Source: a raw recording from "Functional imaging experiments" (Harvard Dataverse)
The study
The authors use two-photon imaging of one mushroom body output neuron type (MBON03, MBON04 or MBON22) in 27 tethered Drosophila, each recorded in five 5-minute trials: alone, before, during, 1 h after and 2 h after a second fly enters the arena.

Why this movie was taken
It is the fifth trial of one group-housed fly (housing inferred from the label "gro"), 2 h after the second fly entered, still together; the first, alone trial is the control. The adult female is head-fixed on an air-supported ball. MBON04 (MBON-beta'2mp-bilateral) neurites express GCaMP6s and tdTomato. Three panels show one field: top, green, GCaMP6s (calcium); middle, GCaMP6s dF/F, black (0 or less) through purple and orange to pale yellow (1 or more), F0 being each pixel's 20th percentile in this movie; bottom, magenta, tdTomato, a calcium-insensitive structural marker. Single plane, 0.311 µm/pixel, orientation unknown; 300 frames 1.00 s apart, 0 to 300.6 s from scan start, each a mean of 8 raw frames. There is no timed stimulus; walking and encounters are not shown. Frames are rigidly aligned and smoothed, with exposed edges filled by reflection; drift, deformation and bleaching are uncorrected, so changes shared with tdTomato may not be calcium. The authors excluded the first minute from analysis.

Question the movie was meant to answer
Does MBON04 calcium activity vary during this trial, when and where, and is any change absent from tdTomato?

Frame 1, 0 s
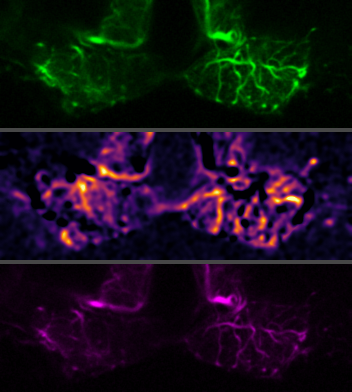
MBON04 is a mushroom body output neuron with one homologue per hemisphere. Work elsewhere describes it as glutamatergic, with sparse dendrites in β'2mp and dense axons in both hemispheres (PMC4273437). Cholinergic Kenyon cells drive it, dopaminergic neurons are thought to adjust those synapses, and other output neurons synapse on its axon (PMC7909955). Activating it together with related β'2 output neurons promotes avoidance (PMC4273436). Its calcium should therefore reflect how strongly odour, internal state or company drives this output. This trial asks whether that activity fluctuates after 2 h with another fly, although encounters and walking are hidden, so no change can be tied to a behaviour.

The neurites form two arbors, one per hemisphere, joined by a faint process across the midline, with thicker bundles running beside the midline. A single plane cannot say whether these arbors are dendrites, axons or both, nor which homologue each branch belongs to. One arbor shows crisp, stout branches and the other a finer, dimmer mesh, probably because the plane cuts them at different depths. GCaMP6s fills the same branches as tdTomato, so raw brightness mostly maps neurite thickness and expression.

At the start, dF/F is high in the midline process and parts of both arbors, yet at or below baseline in some of the brightest branches and bundles. Such side-by-side opposites suggest that the tissue sat at a slightly different position from later, so raised calcium cannot yet be claimed, particularly in this excluded first minute.

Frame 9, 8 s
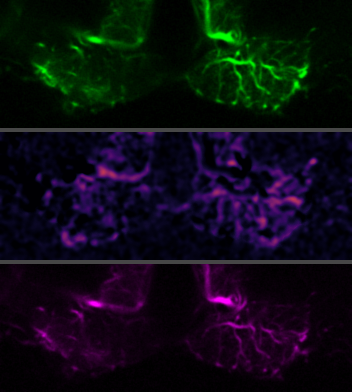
MBON04's calcium signal probably declines over the first seconds, while the brain also shifts in depth, perhaps as the fly moves. The midline process loses about half its excess brightness in GCaMP6s and tdTomato alike, and the medial downward branch of the crisper arbor fades in both. Calcium cannot dim tdTomato, so these neurites have largely slipped out of the plane.

The timing is mixed. dF/F falls over about 5 s, rebounds near 7 s in the same branches, then drops within about a second. At the rebound the below-baseline patches deepen alongside the bright branches, as displacement would produce, whereas a rise in calcium should lift neighbouring branches together.

Movement does not explain everything. The tissue sits in nearly the same place at 1 and 7 s, yet the fine mesh loses 20 to 25% of GCaMP6s signal in both arbors against 5 to 8% of tdTomato. MBON04 may therefore have begun the trial more active and then relaxed. The onset of laser scanning can itself change fluorescence, though, so this excluded period cannot show that the decline was neural.

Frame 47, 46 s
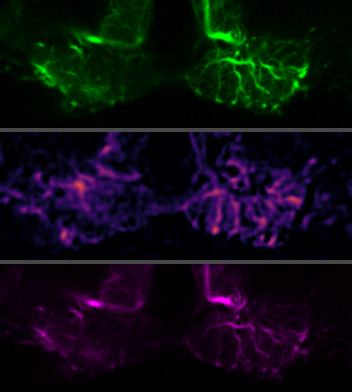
MBON04 probably becomes briefly active in the finer arbor near 24 s, then modestly active in both hemispheres by 46 s, on top of repeated tissue movement. At 24 s the finer mesh holds about 9% more GCaMP6s signal than at 28 or 30 s, while tdTomato there differs by less than 2% and the crisper mesh hardly changes. That favours calcium, perhaps from input to one side. Near 46 s dF/F fills the fine mesh between the stout branches of both arbors and remains raised in thin processes lateral to the finer arbor. From 44 to 46 s the meshes gain 5 to 8% against 1 to 2% in tdTomato. A shared rise could reflect common Kenyon cell drive or coupling across the midline, but neither is shown.

Much of the remaining fluctuation looks like displacement. The midline process and medial downward branch return strongly at 14 s, weaken unevenly, nearly vanish at 33 s and reappear by 40 s, with below-baseline patches beside them when the pattern is strong. The plane shift described at 8 s was therefore reversible, not a lasting settling.

At 46 s a below-baseline rim still borders the lateral edge of the crisper arbor, so movement inflates some of the rise. Both rises fall within the excluded first minute.

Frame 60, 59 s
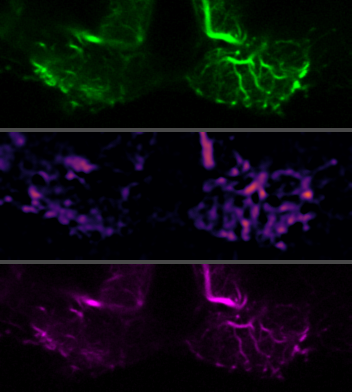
MBON04 probably holds its modest calcium rise for several seconds, before a tissue shift makes activity unreadable. From 48 to 50 s the displacement pattern weakens, yet dF/F fills the fine mesh of both arbors fairly evenly and tdTomato shows no matching gain. This supports the bilateral rise inferred at 46 s, although that frame's hot branches were mostly movement. By 57 s the finer arbor has dimmed while the crisper one stays mildly raised. The activity may be declining unequally, but a tilt of the brain could do the same.

The change between 57 and 59 s is mainly displacement. The crisper arbor's medial downward branch disappears and its bundle beside the midline strengthens in both GCaMP6s and tdTomato, while the other bundle's medial horizontal stretch fades in both. Earlier the midline process and that medial branch rose together without such a strong bundle signal, so the plane has probably moved to a different position, still within the excluded first minute.

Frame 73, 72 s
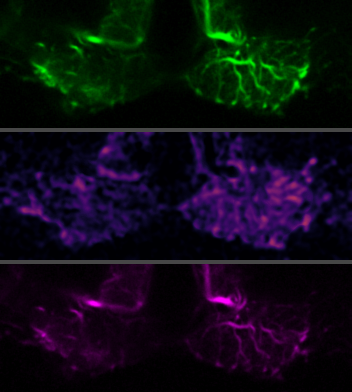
MBON04 probably becomes more active in both hemispheres between 61 and 68 s, in the clearest calcium rise so far and the first after the excluded minute. By 61 s the tissue has largely slipped back: the medial horizontal stretch of the finer arbor's bundle returns in both GCaMP6s and tdTomato, so the shift at 59 s was brief. dF/F is then low in both arbors, spreads through their fine mesh by 63 s and is fullest near 68 s, more strongly in the crisper arbor. tdTomato shows no comparable gain, and the filling is nearly even rather than paired with below-baseline patches.

A seconds-long climb fits sustained or repeated synaptic drive better than one brief burst, though its source is hidden. The dip at 70 s and partial recovery by 72 s are less certain, because that horizontal stretch weakens and returns too, suggesting renewed movement. The crisper arbor's larger signal may reflect sampling depth rather than unequal activity.

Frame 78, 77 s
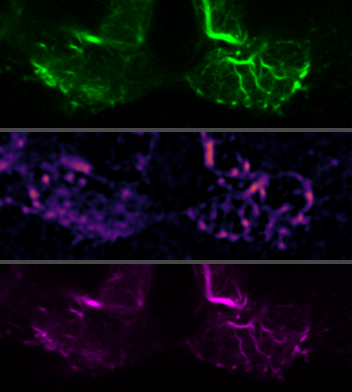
MBON04 probably produces its strongest calcium rise so far, mainly in the crisper arbor, and the signal then falls quickly. dF/F climbs there from 72 to 73 s and by 74 s fills the mesh between branches almost evenly, while tdTomato shows no comparable gain. The finer arbor fills more weakly around 74 to 75 s. This supports the renewed activity suspected at 72 s, although the hot lower margin at 73 s may include movement.

The signal weakens between 75 and 76 s, when the crisper mesh is still filled but dimmer. A drop in synaptic drive, with calcium being cleared, could explain this. By 77 s displacement obscures the rest: the finer arbor's medial horizontal stretch fades in both GCaMP6s and tdTomato, and an oblique process enters the top of the crisper arbor. Its mesh reads near baseline while the finer arbor's mesh remains raised, so either tilt or unequal decay is possible.

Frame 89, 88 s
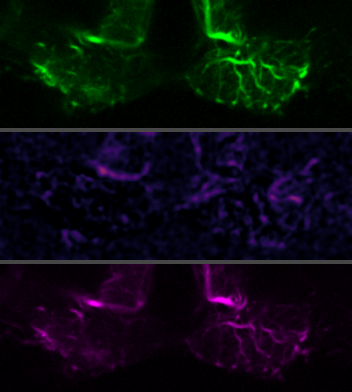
MBON04 probably returns close to its low state by 88 s, after the two arbors lose calcium at different times. The tissue at 84 s repeats the 77 s displacement, with the same bundle beside the midline and oblique process raised, so the two moments serve as a rough position-matched comparison. The finer arbor's mesh is filled at 77 s but mostly empty at 84 s, while the crisper arbor looks similar at both. The finer mesh is also still mildly filled at 79 s, once the tissue has slipped back. This favours unequal decay over tilt as the explanation at 77 s, perhaps through separate local inputs or clearance in each hemisphere.

A smaller, brief rise probably follows at 81 s, mainly in the crisper mesh and without matching tdTomato gain; it weakens by 82 s. At 88 s both meshes are low. The finer arbor's medial horizontal stretch stands out, but tdTomato strengthens there too, so its signal mostly reports plane position.

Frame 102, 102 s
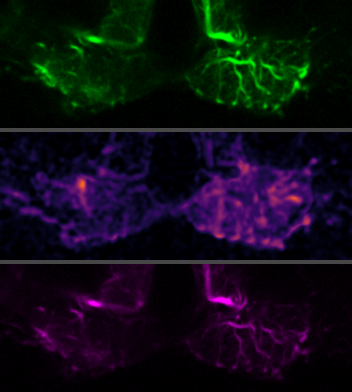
MBON04 probably stays quiet for about 10 s, then becomes active in both hemispheres within about 2 s, in one of the clearest rises so far. Both meshes remain near baseline from 88 to 98 s, which supports the low state inferred at 88 s; the bundle segment flaring at 92 s looks like brief displacement, since the mesh does not fill with it.

At 100 s the midline process and selected branches brighten beside below-baseline gaps, again suggesting movement. By 102 s those gaps have filled almost evenly across the crisper arbor and more weakly across the finer one, while tdTomato shows no comparable gain. The hottest branches were already raised at 100 s, so displacement probably inflates them.

The bundles beside the midline rise little. Calcium may enter mainly in fine arbor branches, where synaptic input could act and small volume favours large changes. The near-joint onset suggests shared drive, perhaps from Kenyon cells, though movement may accompany it.

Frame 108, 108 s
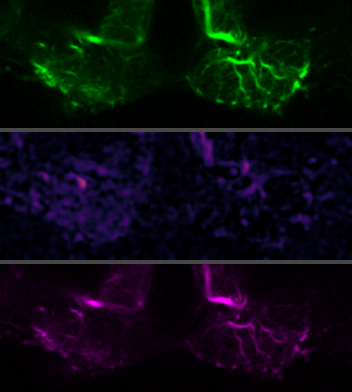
MBON04 probably sustains the rise that began by 102 s for about 3 s, dips slightly at 103 s, then loses calcium quickly in the crisper arbor. At 104 s that mesh is filled most evenly, and the hot branches of 102 s no longer stand out. This strengthens the case that calcium, not displacement, filled the mesh. The refill after the dip suggests renewed or fluctuating synaptic drive.

From 105 to 108 s the crisper mesh empties to near baseline while tdTomato still shows its stout branches at similar strength. A fall over about 3 s fits input stopping and calcium being cleared, with slow GCaMP6s unbinding adding to the tail. Movement complicates 106 to 107 s, when below-baseline gaps appear along the bundle and a streak crosses the upper arbor.

The finer arbor rises less but keeps a diffuse, mild signal at 108 s. This resembles the lag near 77 s and again suggests that the hemispheres share onset more than decay, although a tilt could contribute.

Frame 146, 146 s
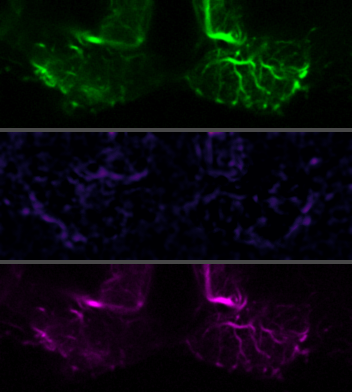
MBON04 probably loses almost all remaining calcium in both arbors by 110 to 112 s, then becomes active again from 113 s, this time most lastingly in the finer arbor. The tissue sits in nearly the same displaced position at 110 and 113 s, with the midline process and branches hot beside below-baseline gaps. Yet the finer mesh gains about 12% in GCaMP6s between them while tdTomato falls about 2%. The hot branches at 114 s are therefore displacement, but the filling mesh is probably calcium. It peaks near 115 s, when the crisper mesh joins more weakly.

The crisper arbor empties within about 4 s, whereas the finer mesh stays diffusely filled at 121 and 127 s and fades by 131 s. That is too long for simple clearance after one short burst, so continued or repeated weak input to one side is likely, although a persistent tilt could contribute.

At 133 s the crisper mesh fills evenly, without matching tdTomato gain, while the finer arbor is only weakly raised. This reversed balance suggests that the hemispheres can be driven partly independently. By 140 s both meshes are near baseline, and they remain low at 146 s; the faint bundle and lateral-edge outlines probably reflect a small shift.

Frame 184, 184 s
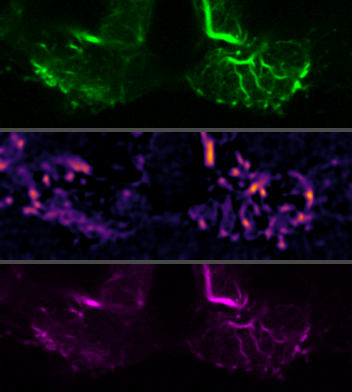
MBON04 probably leaves its quiet state between 152 and 159 s with a rise mainly in the crisper arbor, then shows weaker, repeated rises in both hemispheres up to 180 s. At 159 s the crisper mesh fills almost evenly and the finer one only faintly, without matching tdTomato gain, repeating the unequal balance at 133 s. The crisper mesh dims at 161 s and refills at 162 s, and both meshes are nearly empty by 168 s. They are mildly filled again at 171 s, when the finer arbor is at least as strong. The crisper mesh drops back near baseline around 175 s, and both are filled once more at 178 to 180 s. Such separate, seconds-long episodes suggest intermittent synaptic drive rather than one event clearing or one sustained level.

The tissue at 152 and 165 s has similar displacement, with the same bundle and oblique process raised, yet the meshes are empty at 152 s and partly filled at 165 s. GCaMP6s is about 17% higher there in both meshes against 4% for tdTomato, which favours calcium over movement.

The hot spots at 184 s are mostly a stronger version of that displacement: the oblique process enters and the finer arbor's medial horizontal stretch fades in both GCaMP6s and tdTomato. Some activity may persist beneath, but this is not a clear new peak.

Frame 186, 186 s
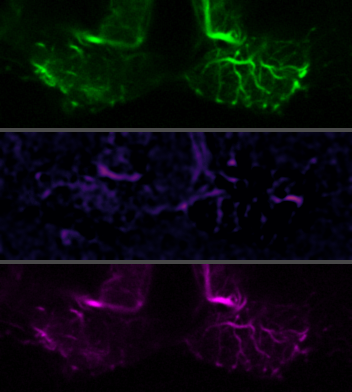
MBON04 probably loses calcium in the crisper arbor between 184 and 185 s, then reads close to its low state at 186 s. The first step is the more informative: the oblique process stays in view and tdTomato shows nearly the same branches, yet dF/F falls across the crisper arbor's branches and partly filled mesh. A calcium drop at an almost matched position means the hot pattern at 184 s included some real activity, strengthening what was only a possibility there. The finer arbor changes much less over that second, again suggesting that the two hemispheres' calcium need not fall together. Reduced synaptic drive followed by clearance could explain the fall.

The second step is mainly the tissue slipping back: the finer arbor's medial horizontal stretch returns and the oblique process leaves in both GCaMP6s and tdTomato. The crisper mesh is then at or below baseline, while the finer mesh keeps only a faint haze. How much calcium fell during this step cannot be separated from movement.

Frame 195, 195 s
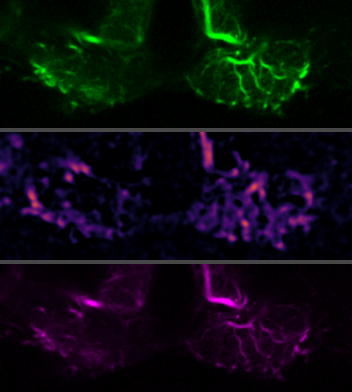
MBON04 probably climbs gradually into a new active phase, mainly in the crisper arbor. At 187 s its mesh sits near baseline, confirming the low state suspected at 186 s, although the deepest gaps then were probably displacement, since they accompanied the midline process and vanished with it. Signal appears in patches by 189 s, spreads through the crisper mesh by 191 to 192 s, and fills it almost evenly at 193 s. tdTomato shows much the same branches throughout, so calcium is the better explanation. A rise over about 5 s suggests sustained or accumulating synaptic drive rather than a single burst. The finer arbor gains only slightly, as at 133 and 159 s.

At 195 s the tissue shifts again: the oblique process enters and the finer arbor's medial horizontal stretch fades in both GCaMP6s and tdTomato. The hot bundle and branches are therefore mostly movement. The crisper mesh remains partly filled, unlike the similar displacement at 152 s, so some calcium probably persists, but a further increase cannot be claimed.

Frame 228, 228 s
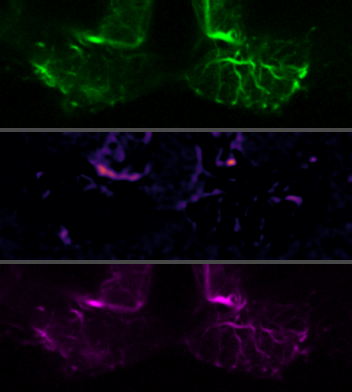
MBON04 probably produces a series of short calcium rises in the crisper arbor, while the finer arbor mostly quietens. The crisper mesh dims to near baseline by 200 s as the finer one keeps a haze. At 201 s both are filled diffusely and evenly without matching tdTomato gain. The crisper signal then grows at 202 to 203 s as the finer one empties, and by 207 s it has faded. A drive that reaches one arbor but not the other would explain this better than a signal simply persisting from 195 s.

At 210 to 211 s the crisper mesh fills again, mainly in its lateral half, with only a brief finer response at 210 s. At 215 s it brightens across both halves. The tissue was in a similar position at 212 s, yet GCaMP6s is about 12% higher in the crisper mesh at 215 s against 2 to 3% for tdTomato, and the finer mesh stays low. A weaker filling at 218 to 221 s is fullest near 220 s and gone by 222 s. Repeated input to part of the arbor could produce these pulses, although slight tilts may add to them.

At 228 s both meshes read below baseline, which fits low activity. The finer arbor's medial horizontal stretch and the crisper arbor's medial downward branch strengthen in both GCaMP6s and tdTomato, so these bright spots mostly report a plane shift, which may also deepen the apparent low.

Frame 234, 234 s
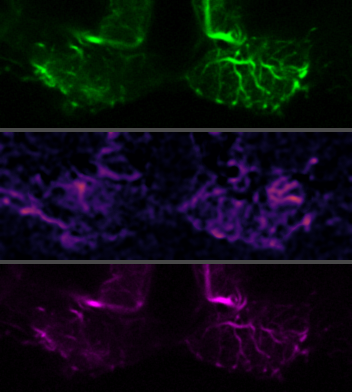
MBON04 probably leaves its low state with a stepwise calcium rise in both hemispheres. At 231 s both meshes are still near or below baseline, although the finer arbor's medial horizontal stretch and the crisper arbor's medial downward branch have weakened, so the low at 228 s was probably more than a plane shift. Within a second, dF/F appears in patches across both arbors, holds at about that level at 233 s, then spreads through much of both meshes by 234 s. tdTomato shows nearly the same branches without a matching gain, which favours calcium.

The near-joint onset resembles that at 102 s and suggests shared drive, while the pause fits input arriving in steps. The finer arbor takes part more equally than at 193 s, and thin processes lateral to it brighten too, as at 46 s, so calcium probably rises beyond the main mesh. The crisper arbor's hottest lateral branch was already raised at 228 s, so displacement may inflate that spot.

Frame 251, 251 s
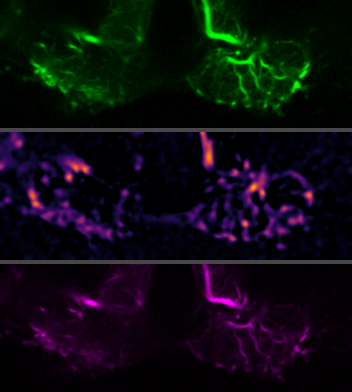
MBON04 probably completes one bilateral calcium rise near 235 to 236 s and produces a second near 243 to 244 s. The first keeps growing after 234 s: compared with 231 s, GCaMP6s in the mesh is about 21% higher in the crisper arbor at 235 s and 15% higher in the finer one at 236 s, while tdTomato gains only about 1 to 4%. Hot spots inflate single branches, but the rise itself was largely calcium. Both meshes dim by 238 s without emptying. The crisper mesh refills from 241 s, almost evenly by 242 s, and the finer one follows by 243 to 244 s. Two peaks 8 s apart suggest renewed, mostly shared drive.

By 247 to 248 s the crisper mesh is close to baseline but the finer one keeps a mild haze, resembling the slower decline near 77 and 108 s.

The hot pattern at 251 s is mainly displacement: the oblique process enters and the finer arbor's medial horizontal stretch fades in both GCaMP6s and tdTomato. A weaker version at 245 s had fuller meshes, so calcium has probably fallen since. Compared with the same displaced position in the quiet spell at 143 s, however, the crisper mesh holds about 13% more GCaMP6s without more tdTomato, so some activity probably persists there.

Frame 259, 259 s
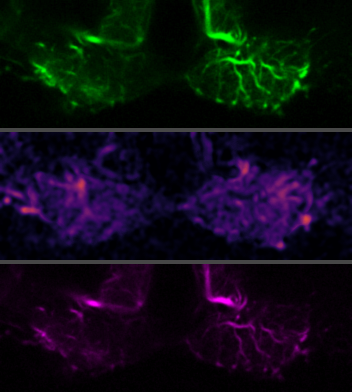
MBON04 probably switches from a low state to one of its most evenly bilateral calcium rises within about 2 s. By 252 s the displacement seen at 251 s has reversed, and by 253 s both meshes lie near or below baseline, so any calcium remaining in the crisper arbor has cleared. A faint signal fills mainly the finer arbor at 254 s and has largely faded by 255 to 256 s, perhaps a small, local input to one hemisphere.

Between 257 and 258 s both meshes fill together, and by 259 s the signal is fuller and nearly even, 13 to 17% above 257 s in GCaMP6s against 2 to 4% in tdTomato. Relative to tdTomato, the stout branches within the arbors rise somewhat less than the mesh and the midline bundles not at all. This again places the rise in the arbors, where synaptic input could act. Joint onset suggests shared drive, such as common Kenyon cell input. Thin processes lateral to the finer arbor brighten too, as at 46 and 234 s.

The crisper arbor's hot lateral edge at 258 s borders a below-baseline gap, so slight movement probably inflates that spot, but the gap has filled by 259 s.

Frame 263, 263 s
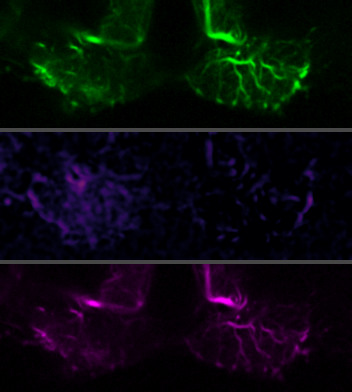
MBON04 probably loses calcium rapidly in the crisper arbor and more slowly in the finer one, the clearest case so far of shared onset followed by unequal decay. At 260 s both meshes are still filled, though the crisper arbor has begun to dim in both its medial and lateral halves. Its mesh breaks into patches at 261 s, is nearly empty at 262 s and lies at or below baseline by 263 s, apart from a thin lateral rim. The finer mesh fades only gradually, keeping about half its signal at 263 s as a diffuse haze.

tdTomato shows nearly the same branches at 259 and 263 s, so tilt is a weaker explanation than it was near 77 and 108 s. Continued weak input to one hemisphere, or slower clearance there, could sustain the haze; the frames cannot separate these. The bundle beside the crisper arbor and a few branches stand out most at 261 s as the mesh empties, so brief movement probably adds those spots.

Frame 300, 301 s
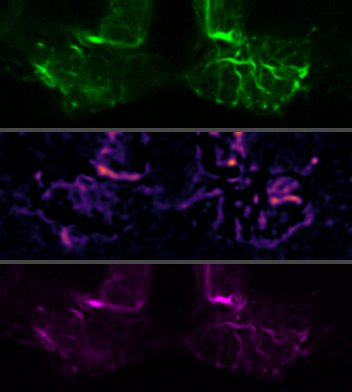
MBON04 probably has two more rises mainly in the crisper arbor, falls to its lowest state, and begins another bilateral rise as the trial ends. At 268 to 269 s the crisper mesh fills almost evenly without matching tdTomato gain, while the finer one keeps much the same haze as at 263 s. This reversal of balance within 6 s again suggests that each hemisphere can receive partly separate drive. Both meshes are empty by 276 s. The crisper mesh then refills within about 2 s, holding 24% more GCaMP6s at 279 s than at 276 s against 3% more tdTomato, while the finer one responds weakly; by 281 s only traces remain.

From about 285 to 299 s both meshes stay low, which fits weak synaptic drive, although tdTomato dims a little too. The bundle and branch spots at 275, 284 and 290 s repeat without mesh filling, so they are probably displacement.

At 301 s the crisper arbor's medial downward branch and the finer arbor's horizontal stretch strengthen in both markers, so the plane has shifted. The tissue held nearly the same position at 228 s, however, and both meshes now carry about 16% more GCaMP6s with only 1 to 2% more tdTomato. Calcium is probably rising under the movement.

Overall, MBON04 probably does vary during this trial, in seconds-long rises of the arbors absent from tdTomato, but their cause remains hidden.

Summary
MBON04 turns Kenyon cell input, adjusted by dopamine, into an output linked elsewhere to avoidance. Here its two arbors, one per hemisphere, probably showed repeated, seconds-long calcium rises separated by quieter periods. Within the excluded minute came a finer-arbor rise near 24 s and a modest bilateral one at 46 to 51 s. Clearer ones with varying balance followed near 63 to 68, 73 to 75, 102 to 105, 235, 243 and 258 to 260 s, and another was starting at 301 s. Rises near 133, 159, 193, 202, 215, 268 and 279 s favoured the crisper arbor; the one at 113 to 127 s lasted longest in the finer arbor. Activity was low near 88 to 98, 111, 152, 228 and 285 to 299 s. These rises filled the arbors within about 2 to 6 s, as rapidly recruited synaptic drive could do, and faded as that drive probably weakened and calcium was cleared. Brain movement repeatedly carried other neurites into the plane, producing much of the hot pattern at 0, 59, 77, 184 and 251 s.

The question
Largely yes for calcium variation, no for its cause. MBON04 calcium probably varies on a scale of seconds, in both arbors and hardly in the midline bundles. The best evidence is even mesh filling without matching tdTomato gain at 68, 74, 104, 243, 259 and 279 s, and comparisons at matched tissue position: the finer mesh differs by 10 to 12% between 77 and 84 s and between 110 and 113 s, and both meshes by about 16% between 228 and 301 s, while tdTomato differs by 2% or less. The stout branches that stand out at 0 and 251 s shift in tdTomato too, so they are not clear calcium events. Faint tdTomato mesh, a single plane and uncorrected motion limit certainty. This fly's alone trial also shows GCaMP6s changes that tdTomato lacks, somewhat smaller than here, but the plane may differ between trials. Without visible behaviour, one fly cannot show an effect of company.

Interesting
First, the hemispheres usually rise together but can fall separately: the finer arbor keeps a haze near 108 and 263 s after the crisper one empties, yet empties first near 203 and 280 s. Shared Kenyon cell drive with separate local input or clearance could explain this. Confidence is moderate, because the plane samples each arbor differently and each MBON04 sends axons to both hemispheres (PMC4273437), so an arbor is not one cell. Fast volumetric imaging of single labelled MBON04 cells with tdTomato correction would test it, followed by silencing inputs on one side.

Second, rises fill the fine mesh most, the stout branches of the arbors less, and the bundles hardly at all. Calcium may enter near synapses without spreading strongly along the neuron. These could be Kenyon cell inputs or the axo-axonal inputs MBON04 receives from other output neurons (PMC7909955). Confidence is moderate, since thick bundles have larger volume and higher baseline. Imaging voltage alongside calcium, or blocking Kenyon cell transmission, could separate local entry from spiking.

Third, the brain returns about 20 times to one recognisable displaced position, and some rises, as at 100 to 102 s, accompany displacement. A shared motor or arousal state might drive both. Confidence is high for recurrence, low for the link, because mesh signal follows position only weakly. Synchronised video of walking and proboscis movement, with motion-corrected volumes, would test this.

